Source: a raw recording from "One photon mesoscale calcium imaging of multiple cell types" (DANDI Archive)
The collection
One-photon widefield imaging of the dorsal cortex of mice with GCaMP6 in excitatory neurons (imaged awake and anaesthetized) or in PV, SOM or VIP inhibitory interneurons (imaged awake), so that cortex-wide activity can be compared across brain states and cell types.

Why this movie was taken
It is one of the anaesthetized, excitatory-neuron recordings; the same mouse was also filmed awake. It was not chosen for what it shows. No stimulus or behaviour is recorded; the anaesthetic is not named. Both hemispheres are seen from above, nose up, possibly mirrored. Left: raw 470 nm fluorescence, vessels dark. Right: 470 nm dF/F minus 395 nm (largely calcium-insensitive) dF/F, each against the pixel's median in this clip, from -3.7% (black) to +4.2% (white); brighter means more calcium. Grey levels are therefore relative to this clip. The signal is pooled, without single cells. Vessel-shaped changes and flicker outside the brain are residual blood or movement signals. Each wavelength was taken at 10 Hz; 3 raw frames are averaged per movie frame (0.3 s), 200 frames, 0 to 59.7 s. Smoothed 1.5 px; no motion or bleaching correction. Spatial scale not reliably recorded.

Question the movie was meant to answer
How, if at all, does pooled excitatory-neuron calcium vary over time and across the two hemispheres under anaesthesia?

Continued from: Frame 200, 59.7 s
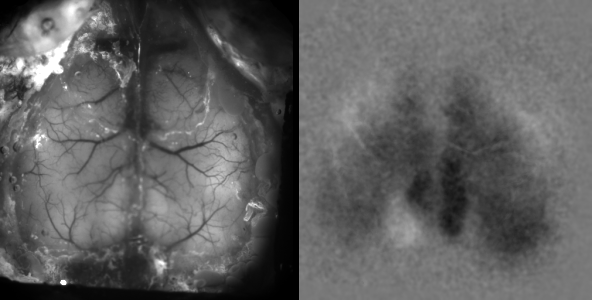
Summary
Excitatory neurons recruit one another through recurrent, callosal and thalamic connections; firing admits calcium, which brightens GCaMP6. Under this anaesthetic, pooled calcium alternated between raised and lowered phases, consistent with Up and Down states, often within 0.3 s. Nearly cortex-wide rises (0.6, 2.1, 3.6, 20.4, 37.5 and 49.8 s among others) and nearly cortex-wide quiet phases (1.2, 6.0, 13.5, 18.0, 42.6, 45.0 and 54.0 s among others) recurred through most of the minute, with regional states between them; from 4.8 to 10.8 s no rise was cortex-wide. Retrosplenial-like strips made the largest swings. They sometimes lagged or opposed lateral cortex, but fired before medial frontal cortex at 27.3 and 48.9 s and stayed active at 33.9 to 34.8 s and 48.9 to 49.8 s. Visual-like cortex kept its own timing, active as other areas fell silent at 4.8, 11.7 and 13.5 s. The clip ended broadly quiet with one posterior focus left from bilateral activity. Shared thalamic or callosal drive probably aligns the hemispheres, while potassium currents, synaptic depression and inhibition, whose shares in ending Up states are unresolved in other work (PMC4712264), probably help decide which areas join. None of these mechanisms was measured.

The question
The movie answers this clearly for description, only partly for dynamics and not for mechanism. Pooled calcium varies strongly, and about half of its fluctuation power lies above 0.5 Hz. Matching areas on the two sides change together with no lag resolved at 0.3 s (correlation 0.79 in visual-like cortex to 0.98 in frontolateral cortex), but strength and duration often differ, as in the one-sided foci at 17.7, 42.6, 44.7 and 59.7 s. Waves in isoflurane-anaesthetized rats typically cross the cortex within 0.1 s (PMC7835516), so origins and directions are uncertain here. Values are relative to each pixel's median, and residual blood signal remains. In an awake clip of the same mouse, retrosplenial-like swings were about half as large and lateral sensorimotor cortex varied at least as much. Another anaesthetized mouse was slower and more uniform, so single clips cannot show which features anaesthesia causes.

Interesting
1. Retrosplenial-like cortex dominates and changes partners: it was low while lateral cortex was active at 8.7 and 47.1 s, but active with medial frontal cortex at 27.6 and 49.5 s. On average it was weakly and positively coupled to other areas. Other work found retrosplenial activity most prominent in deep isoflurane anaesthesia (PMC11116703). This could mean switchable thalamic or cortical drive. The pattern is clear; the cause is uncertain. Test: map areas, compute time-varying correlations over longer recordings at graded anaesthetic depth, and silence thalamic inputs.

2. Local active states can become one-sided. At 17.1 s and 59.7 s bilateral activity persisted in only one hemisphere, and at 42.6 s one sensorimotor focus outlasted a shutdown that silenced its weaker counterpart. Local excitability may override interhemispheric coupling. I am confident of the asymmetry, but strongly unequal visual-like foci mostly favoured the same hemisphere, so unequal optical access or expression could contribute. Test: record both sides electrically and silence callosal axons.

3. Deep silence neither requires a strong preceding burst nor always delays recovery (46.2, 48.6, then 48.9 s); at 10.5 and 42.9 s both retrosplenial-like strips swung from the display floor to above median within 0.3 s. Inhibition or lost input may join fatigue in setting depth. Confidence is moderate, since brief bursts could be missed. Test: faster imaging with laminar recordings, and imaging excitatory and inhibitory cells together.

